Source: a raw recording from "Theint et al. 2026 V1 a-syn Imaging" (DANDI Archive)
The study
Lewy body dementias involve alpha-synuclein aggregates in cortical neurons and impaired visual perception. The authors injected primary visual cortex (V1) of Thy1-jRGECO1a mice with alpha-synuclein pre-formed fibrils, which seed aggregates, or a control solution, and imaged the awake mice through a cranial window over the following months.

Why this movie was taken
It is one of many recordings collected to measure spontaneous and visually evoked activity. Mouse 1019, awake and head-fixed in front of a black screen, 6 months after injection; the file does not say which injection it got. Two-photon imaging of upper-layer V1; jRGECO1a brightens in neurons and their processes when they fire and does not report aggregates. Left: fluorescence, fixed contrast. Right: dF/F of the same field against each pixel's 30th percentile in this clip, black 0% to white +63%; faint flickering grain is photon noise. Pixels 1.1 µm, each panel about 410 µm wide. The clip is 59.6 s (150 frames, 0.4 s apart, each averaging 4 raw frames taken at 10 Hz), an excerpt from a 3000-frame recording. Frames were rigidly aligned; motion in depth remains, bleaching is uncorrected, and averaging blurs fast events. No stimulus was shown.

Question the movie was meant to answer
Which neurons are spontaneously active in this field, how often, and are they active together or separately?

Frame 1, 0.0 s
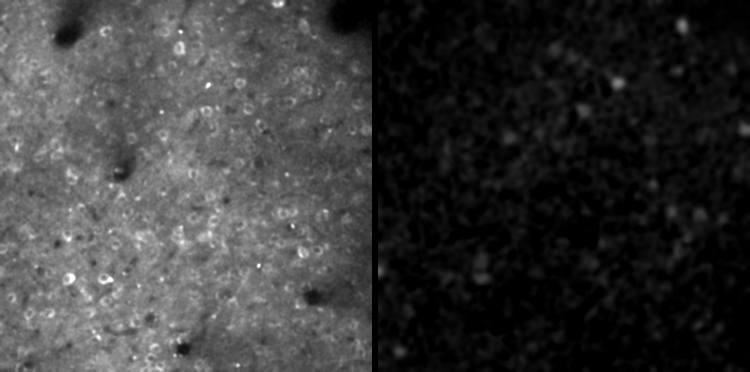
Upper-layer V1 of an awake mouse is firing sparsely here, with only a handful of neurons above their own baseline and no field-wide event. The Thy1 promoter drives jRGECO1a mainly in excitatory neurons. Many somata appear as rings because the sensor fills the cytoplasm and is largely kept out of the nucleus. The haze between them is neuropil, the packed dendrites and axons, and the larger dark gaps are probably blood vessels, which lack sensor. The small, very bright specks are probably sensor accumulated in lysosomes, which no longer responds to calcium, as described for jRGECO1a [PMC4846379, PMC6181368]; some could be processes.

When a neuron spikes, calcium enters through voltage-gated channels and binds the sensor, which brightens quickly. In layer 2/3 of V1 in Thy1-jRGECO1a lines it falls by half in only 110 to 180 ms [PMC6181368], so a short burst should be mostly gone after one or two frames. With a black screen, firing should reflect mostly recurrent cortical input and arousal. The recording asks who fires, how often and whether together; seeded synuclein could alter this, but this mouse's injection is unknown.

Several modest dF/F spots coincide with ringed somata scattered across the field, while most cells and the neuropil stay near baseline. In the close-up, one soma and a patch beside it are weakly raised. A neighbouring soma, among the brightest in raw fluorescence, shows no rise, so resting brightness reflects sensor content or baseline calcium, not current firing.

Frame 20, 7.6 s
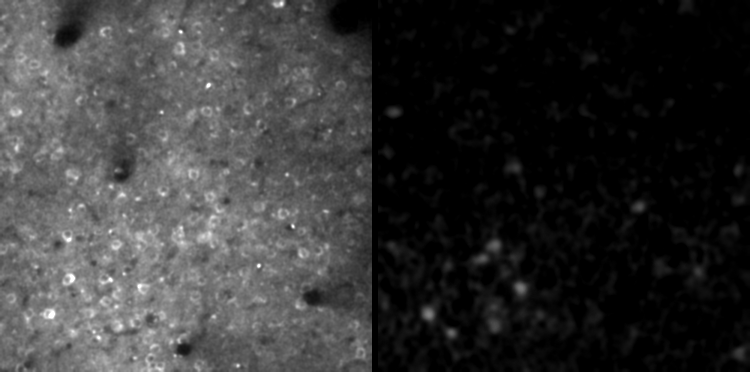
The neurons keep firing sparsely, and the active set turns over within seconds, interrupted once by a brief population lull. Single somata flare beyond the dF/F scale at 3.2, 4.4 and 4.8 s in widely separated places and lose much of the rise within 0.4 s, as short spike bursts should with this fast sensor. One soma at the field's edge peaks at 4.0 s and stays strongly raised to 5.2 s. That is far longer than the sensor needs to decay, so it probably kept firing for more than a second.

At 5.6 and 6.0 s no soma stands out clearly and the diffuse signal sinks about 7% below its usual baseline, while the compact specks, probably unresponsive sensor, keep their brightness. That favours a real drop in shared neuropil and somatic activity over lost light. At 6.4 s the edge soma and two others are raised again, so they fired anew.

Now several somata in the quadrant diagonally opposite the original active group are raised together. This could be a loosely co-active local group sharing input, but one such moment could also be chance. A faint, broad neuropil rise at 2.4 s probably reflects weak shared input too.

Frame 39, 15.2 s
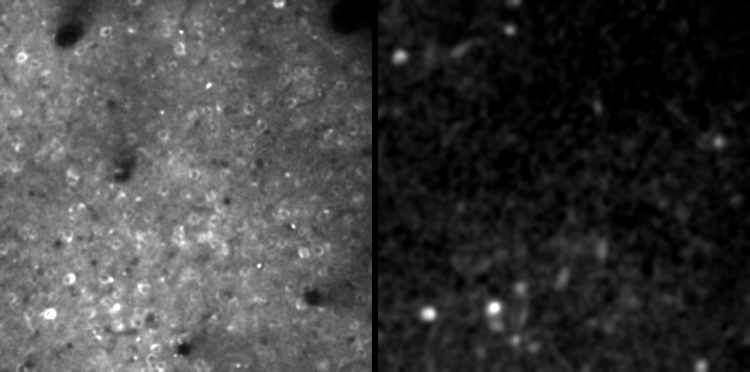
The population falls almost silent twice, then reactivates: the local group from 7.6 s has largely faded by 8.8 s, several cells fire briefly at 9.2 s, and at 10.0 and 11.2 s hardly any cell is above baseline. The diffuse neuropil signal sinks about 6 to 7% at both moments while the compact, probably calcium-insensitive specks hold their brightness and the rings stay sharp. A lull in shared input, perhaps with lower arousal, explains this better than lost light.

Activity returns abruptly at 11.6 s, when about six scattered somata and the neuropil rise together and some persist into 12.0 s. One soma from the earlier local group is among them, and it is raised again at 12.8, 14.0 and, more weakly, 15.2 s, so it fires in several episodes. A distant upper-field cell active at 11.6 s flares again at 13.6 s. Now another earlier member and a neighbouring soma show much stronger responses, probably spike bursts, while distant cells rise too. This recurrence supports a loosely co-active local group, although its members peak at different moments.

Neuropil is also broadly raised, mostly around these cells, as shared input would produce. Some elongated signals may be active dendrites.

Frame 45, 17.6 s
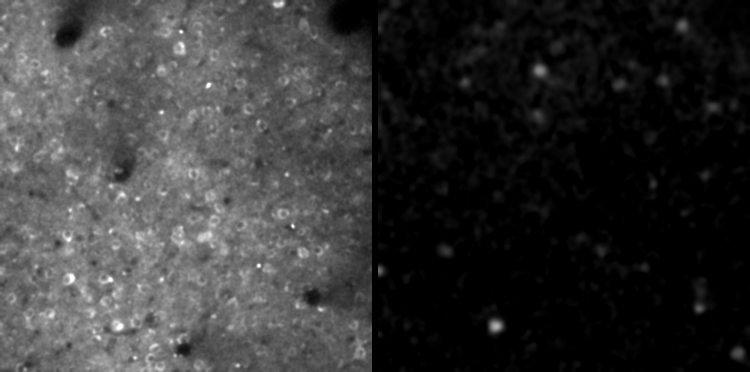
Firing passes from cell to cell, with brief overlap but no field-wide burst. Of the two strongly active local-group somata at 15.2 s, one drops sharply by 15.6 s and rebrightens at 16.4 s, so it probably fired again; the other fades over about a second, longer than the sensor alone needs, so a few more spikes are likely. A soma about 20 µm from the first, only weakly raised at 15.2 s, strengthens by 16.8 s, peaks at 17.2 s and is still clearly raised at 17.6 s, probably through repeated spiking. These neighbours are active close in time but peak separately here.

At 16.4 s three distant somata, one beside a vessel and two at the field's edge, are bright together, hinting at shared drive. At 17.2 s one cell in the opposite half and another at its edge flare, and both are already much dimmer at 17.6 s.

Falls of 60 to 70% within one 0.4 s frame are what the sensor predicts, since its half-decay in this kind of mouse is below 0.2 s [PMC6181368]; they need no movement. The diffuse signal also rises and sinks by a few percent between neighbouring frames, probably as shared neuropil input comes and goes.

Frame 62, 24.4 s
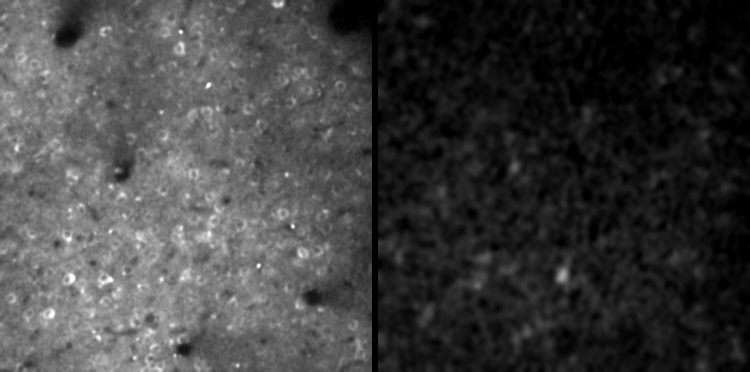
The population stops almost completely at 18.8 s and then returns to sparse, mostly sequential firing. Two somata that flared at 18.0 s fade at 18.4 s, and at 18.8 s no soma stands out even against its own surroundings, while the diffuse signal lies 11% below its usual baseline. The compact specks keep their brightness and the same rings stay in focus, so the cause is probably a real lull in neuropil and somatic activity rather than a depth shift or lost light. The soma brightest at 17.6 s is at baseline until 19.2 s and raised again at 19.6 and 20.0 s, so it fired anew.

A shallower lull follows at 21.2 to 21.6 s, and a different, widely scattered set is active at each later moment. One soma is raised at 22.0 s, back near baseline at 22.4 s and raised again at 23.2 s, as expected for two short bursts. Another, just beside a vessel, flares at 23.2 s, also in raw fluorescence, and is nearly gone 0.4 s later. A third, silent before, now dominates. The diffuse rise by 24.4 s, about 4% above baseline, probably reflects shared neuropil input returning.

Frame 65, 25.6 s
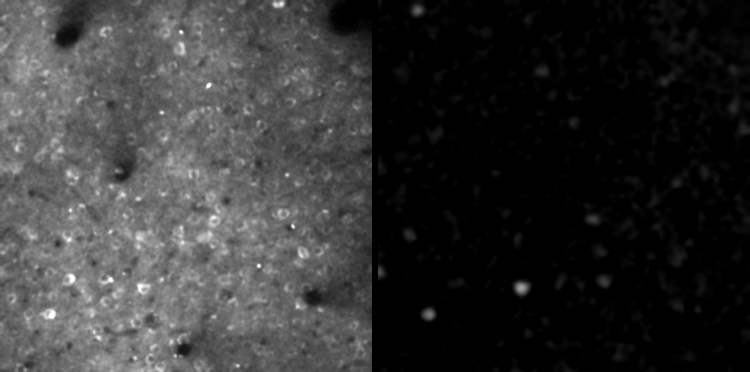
Several neurons now fire nearly together, the clearest near-coincidence so far. Two somata roughly 100 µm apart go from little or no signal to beyond the top of the dF/F scale within one 0.4 s step, at 24.8 s, are still there at 25.2 s and fade by 25.6 s. Both brighten in raw fluorescence too while most rings around them barely change, so this is probably a spike burst in each. Several weaker cells rise in the same frame, and the soma that dominated at 24.4 s is still active.

The activity then spreads out in time: one weak cell strengthens at 25.2 s and a few others first appear, as the earlier dominant soma and most of the weak ones drop away. Brief shared input or a change in arousal could recruit such a subset; both strong somata belong to the local group seen earlier, but one coincidence cannot show that these cells are connected. The neuropil fits a shared input: it is already raised at 24.4 s, peaks about 6% above baseline in the same frame as the cells and sinks slightly below it by 25.6 s, at a speed the sensor can follow.

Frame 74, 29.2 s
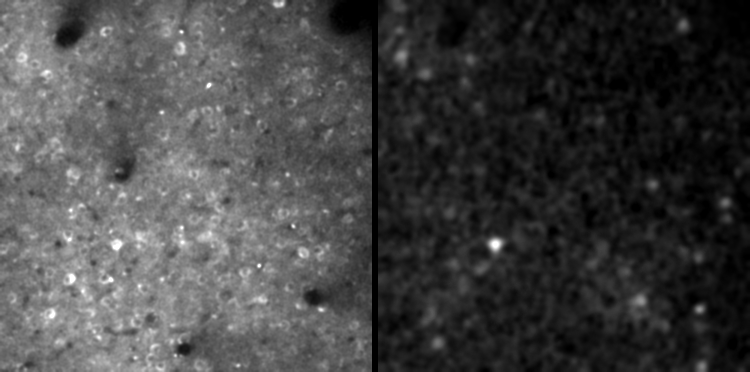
The neurons return to sparse, mostly sequential firing: the near-coincidence at 24.8 s did not grow into a sustained population event. Of the two somata still prominent at 25.6 s, one fades while the other brightens at 26.4 s, probably with further spikes, then is nearly gone at 26.8 s. A different cell flares at 27.2 s, another near the field's edge at 28.0 s, one beside a vessel at 28.8 s, and a widely separated one dominates now. The cells at 27.2 and 29.2 s also stand out in raw fluorescence, so these are probably spike bursts.

A few neighbouring somata in the vessel-side quadrant are weakly raised together at 27.2 and again at 28.8 s, which could reflect shared local input.

An elongated signal hugging another vessel's edge appears at 26.4 to 27.6 s, just after a frame with softened rings, so slight vessel or brain movement may explain it better than dendritic firing. Neuropil is diffusely raised by 5 to 6% from 28.8 s while that vessel stays dark and the rings stay sharp, so shared input is more likely than movement.

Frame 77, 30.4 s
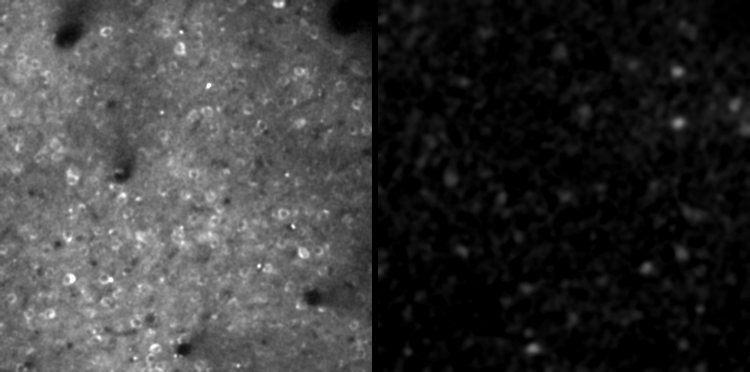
Firing keeps hopping between scattered neurons. The soma that dominated at 29.2 s is almost gone by 29.6 s, when a different cell flares for a single frame. At 30.0 s two somata roughly 200 µm apart become bright together, and both stand out in raw fluorescence too. This is another brief overlap that shared input or chance could produce.

By 30.4 s both are dim but still detectable, as expected one frame after a short burst: in Thy1-jRGECO1a mice the sensor falls by half in under 0.2 s [PMC6181368], so losses this fast need no movement. The diffuse neuropil signal falls at the same time, probably as shared input eases.

One soma is raised from 29.6 to 30.4 s, suggesting more sustained or repeated firing. A cell about 55 µm away is newly raised at 30.4 s, as is another near a distant vessel. Most cells remain near baseline.

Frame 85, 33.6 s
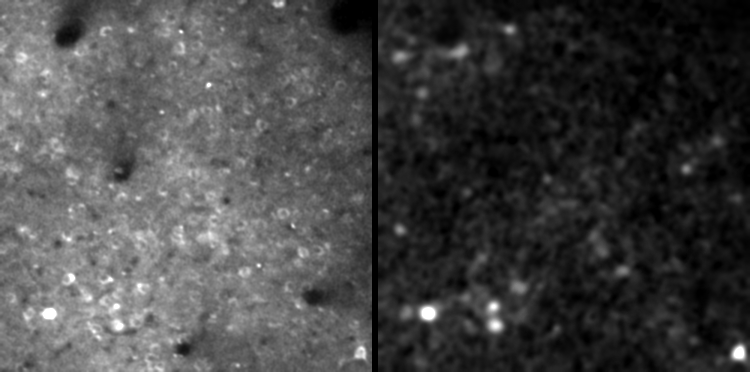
Several neurons become strongly active together at 33.6 s, ending another run of scattered firing broken by a lull. A soma beside a persistently bright ring flares at 31.6 s, with small spots trailing from it that could be a dendrite. At 32.0 s it leaves only a residue, no other soma stands out and the diffuse signal drops to 9% below baseline, yet the specks hold their brightness and the rings stay sharp. This again looks like a real pause in activity, with one cell's calcium signal still fading.

Two somata about 220 µm apart are then bright at 32.4 s. One largely fades by 33.2 s and weakly recovers; the other stays raised and brightens further at 33.6 s, suggesting repeated spiking. A close pair about 70 µm from it, the same neighbours that peaked separately around 16 s, rises weakly at 32.4 s, falls back, then flares strongly with it in the same frame. This repeated pairing is the best hint so far of shared local input, though it does not show a connection.

The edge soma that fired at 4.0 s also flares, with process-like edges in raw fluorescence. Rings are somewhat softer by then and the vessel-edge signal returns, so movement may contribute to some of this apparent coincidence.

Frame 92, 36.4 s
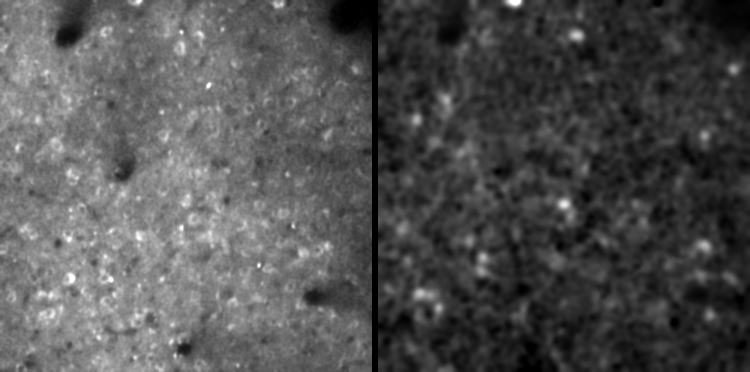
The population becomes more active around a bout of brain movement, giving two further clustered moments, at 35.2 s and now at 36.4 s. The strong lower-field soma and the edge neuron stay bright through 34.4 s and decline over the next frames, which means repeated spiking, since one burst would fade faster. The close pair drops to a residue within one 0.4 s step, as the sensor's decay allows. At 34.4 to 34.8 s the rings smear, probably because the mouse moved.

By 35.2 s, with rings largely sharp again, more than ten scattered somata are raised, including two neighbours beside a vessel, several brightening in raw fluorescence too. A thin process leads from one, possibly a dendrite carrying calcium from back-propagating spikes. This is more cells at once than independent firing would be expected to give, so shared input or arousal probably recruits them.

Most fade by 36.0 s. At 36.4 s the neuropil rises across the whole field to about 13% above baseline, the largest diffuse rise so far. A central soma rebrightens, an edge cell flares and about a dozen sites stand out. Shared, perhaps arousal-linked input fits best, though rings are again softer, so focus may add some of these cells.

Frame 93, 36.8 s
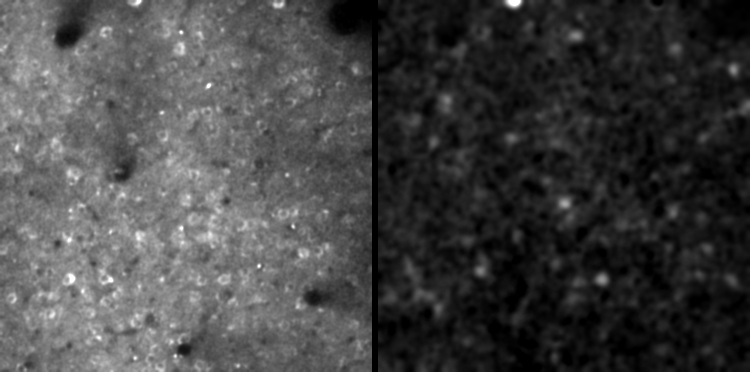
The field-wide event of 36.4 s is subsiding: most of the raised neurons fall back together, while a few keep a clear calcium signal. The edge cell stays very bright, consistent with continued firing, because the sensor would have lost most of a single burst by now. The central soma dims but remains among the strongest, as expected for a burst in decay or with a few added spikes. In a touching pair of signals in the lower field, one nearly disappears and the other persists, so they are probably separate sources with different firing or focus. A soma farther toward the vessel on the opposite side is newly raised, and its ring is also clearer in raw fluorescence; a few spikes are likely, but focus could contribute.

The diffuse rise drops by nearly half within 0.4 s across the field, from about 13 to 7% above baseline. The sensor can follow a fall that fast, so it fits shared neuropil input ending. Somewhat sharper rings show that slight movement is also settling, which may change how many weak cells are seen.

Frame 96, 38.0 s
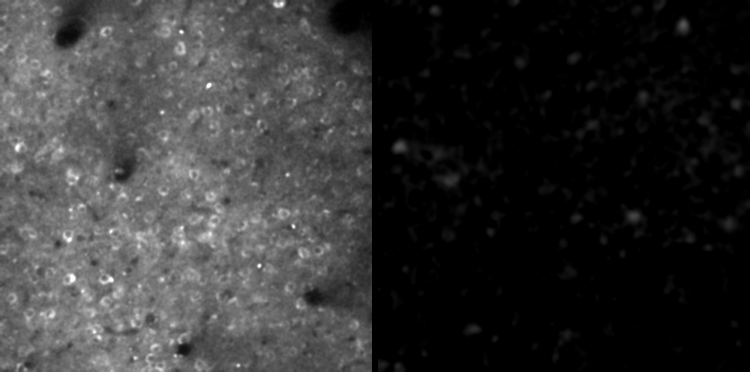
The clustered moment has ended, and the neurons are again firing in brief, separate bursts. As the central soma drops to near baseline, a different soma about 45 µm away flares at 37.2 s beyond the top of the dF/F scale. It also brightens strongly in raw fluorescence while nearby rings change little, so this is probably a spike burst. Only a weak residue remains at 37.6 s and nothing clear at 38.0 s. The edge cell, raised for three frames up to 37.2 s, also loses about three quarters of its signal in one frame. Both falls match the sensor's own fast decay once spiking stops.

At 37.6 s two widely separated somata, one near the upper corner vessel and one on the opposite side, brighten together, including in raw fluorescence. By 38.0 s the first is dim and the second is gone. This single overlap could be shared input or chance.

Another soma stays modestly raised from 37.6 to 38.0 s, and a weak signal appears near the opposite field edge. The diffuse signal has sunk to about 3% below baseline, so neuropil activity is probably low as well.

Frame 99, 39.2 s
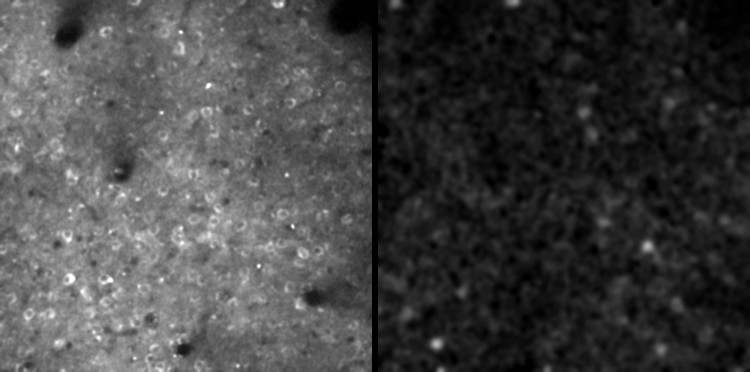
The neurons keep firing sparsely and separately until activity pauses across the field, then rebounds. The modest responses at 38.0 s mostly disappear by 38.4 s, when a soma near the field's edge, beyond the lower vessel, flares and also brightens in raw fluorescence, so a short spike burst is likely. At 38.8 s no soma stands out and the diffuse signal is about 8% below baseline; the last soma leaves a trace, about a third of its rise, as sensor decay predicts. The specks keep their brightness and focus is unchanged, as at 18.8 and 32.0 s, so a quiet population is more likely than lost light.

By 39.2 s the diffuse signal has jumped to about 6% above baseline, the largest rebound of this stretch, as neuropil would do when shared input returns. Two new somata about 255 µm apart dominate, with weaker ones scattered around. The one near the far lower corner also stands out in raw fluorescence, supporting real firing; the other is less distinct there. They start within the same 0.4 s as the neuropil rise, which hints at common drive, but one such onset could be chance.

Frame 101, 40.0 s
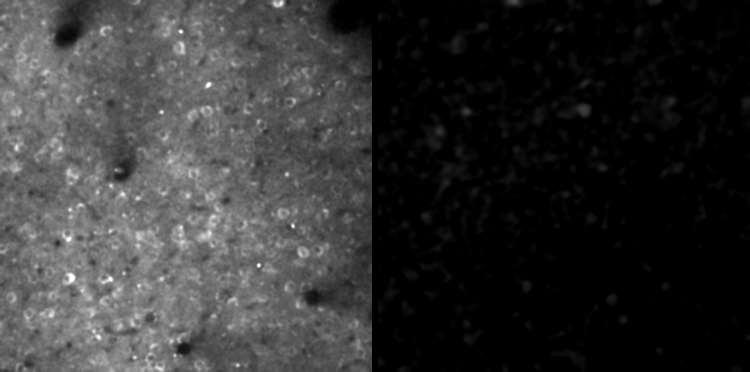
A small local group of neurons becomes weakly active at 39.6 s as the two dominant somata of 39.2 s fall to near baseline. Three or four modest signals rise within about 65 µm of one another beside the lower vessels, so shared local input is possible, though single weak rises like these are near the limit of detection. Three of them remain only faintly detectable at 40.0 s in the same places, as expected for a fading calcium signal.

A cell at the upper field edge brightens further at 39.6 s, probably with more spikes, and leaves a weak residue. Another soma in the upper middle of the field stays raised from 39.2 to 40.0 s, suggesting repeated or more sustained firing.

By 40.0 s most other signals are gone and the diffuse signal has dropped a few percent below baseline, most in the vessel-side lower quadrant. That quadrant swings more than the others throughout the rise and fall of the diffuse signal, so a stronger neuropil fluctuation there explains the unevenness without tilt. The network is probably quiet for a moment.

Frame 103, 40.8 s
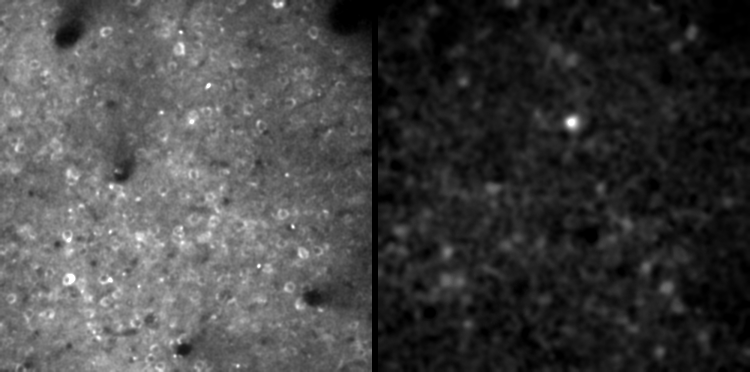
One neuron in the upper middle of the field dominates as firing stays sparse and scattered. Its soma rises weakly at 40.4 s, then goes beyond the top of the dF/F scale at 40.8 s. It also becomes a filled bright spot in raw fluorescence while most nearby rings change little. This two-step rise probably reflects a few spikes followed by more, or a burst straddling the frames. It lies only about 20 µm from the soma that was raised from 39.2 to 40.0 s and is now near baseline, so these neighbours were active in sequence, not together; one handover does not show that they are connected.

Two somata beside the lower vessel brighten weakly, one at 40.4 s and the other at 40.8 s. The second one's ring also sharpens in raw fluorescence, so focus may contribute. The small local group of 39.6 s does not return although the diffuse signal recovers to about 6% above baseline, so its response was brief and the recovering neuropil input does not simply recruit the same cells.

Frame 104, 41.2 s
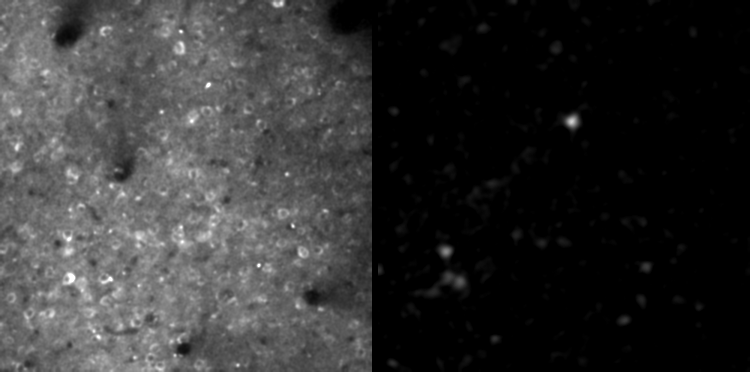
A small group of neurons around the persistently bright ring in the lower field now shows clear calcium signals, while the upper-middle neuron's burst continues at a lower level. That upper soma keeps about 80% of its signal and remains the brightest cell. The sensor alone would have lost more in 0.4 s, so further spikes are likely. In raw fluorescence it has lost its filled look, though focus may contribute.

About 200 µm away, a soma weakly raised at 40.8 s brightens further, and a spot there also becomes clearer in raw fluorescence, so more spikes are likely. Roughly 30 µm from it, a close pair beside the persistently bright ring stays raised, with a faint elongated signal trailing off that could be a dendrite. These cells persist while the diffuse signal drops by about 9% within one frame, so they are active against a falling neuropil background. Shared local input is possible, but a small focus shift near such a bright ring could mimic part of it. Most other weak signals vanish with the neuropil, which probably means that the rest of the population is falling quiet.

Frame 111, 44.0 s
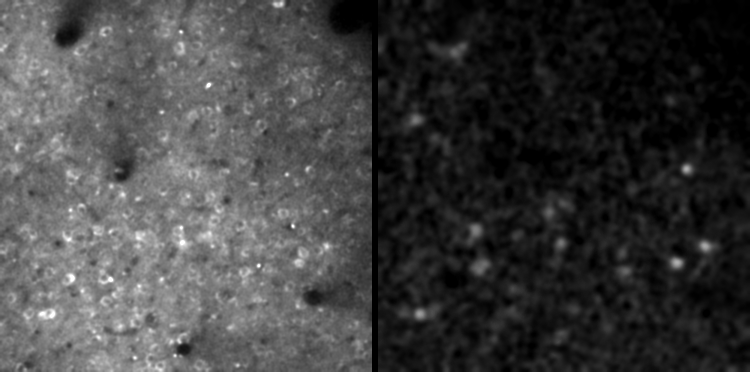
A scattered set of neurons becomes active together by 44.0 s, after a few quiet seconds. At 41.6 s no soma stands out and the diffuse signal is about 6% below baseline while the specks stay bright, another real lull rather than hidden firing. When the neuropil recovers at 42.0 s, the upper-middle soma and the group around the bright ring remain near baseline, so their bursts are over.

One soma near the large corner vessel and another beside the lower vessel are raised at 42.0 and, more weakly, 42.4 s. The second, back at baseline at 43.2 s when the field is quiet again, is raised again at 43.6 s, suggesting another few spikes. At 43.6 s several lower-field somata rise, and two persist into 44.0 s.

About eight somata are then raised, including two about 35 µm apart near the lower vessel and one at the opposite side; these three also brighten in raw fluorescence. Brief shared input or arousal could recruit them, and the neuropil rises with them. Rings are near their usual sharpness, so most of this is probably firing, but the returning vessel-edge signal suggests that some movement adds to it.

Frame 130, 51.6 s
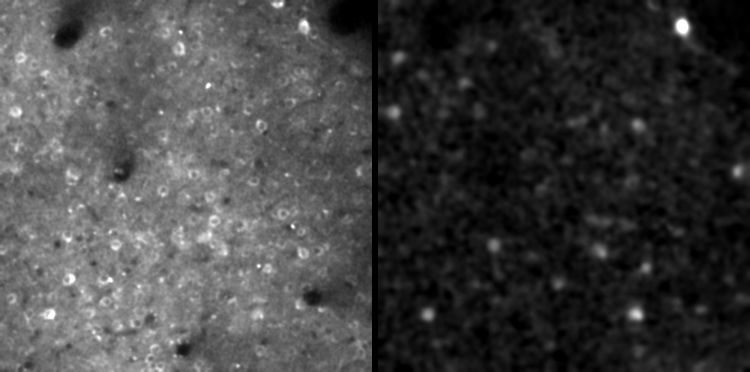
The neurons enter a busier stretch, with more cells active at a time and no field-wide lull, and about ten scattered cells are active together at 51.6 s. Rings are smeared or softened in many frames, so the brain is moving, probably because the mouse is; raised arousal would fit both. Most of the 44.0 s group fades by 45.2 s, but the soma at the opposite side is raised up to then and flares beyond the scale at 46.8 s with two others. Another lower-field soma from the recurring local group is strong from 44.8 to 46.4 s. Further lower-field somata flare at 46.4 s and, about 75 µm away, at 50.4 s, and others at 48.8 s. The flares that also fill rings in raw fluorescence are probably spike bursts.

By 51.6 s a soma near the large corner vessel, at the top of the scale since 51.2 s, dominates. A thin process runs from it, probably a dendrite carrying calcium from back-propagating spikes. The 46.4 s soma is raised again after a gap, so it fired in two episodes. A cell at the opposite edge is raised at both 50.4 and 51.6 s. Shared input or arousal could recruit this set, although chance and focus can also produce overlaps of this size.

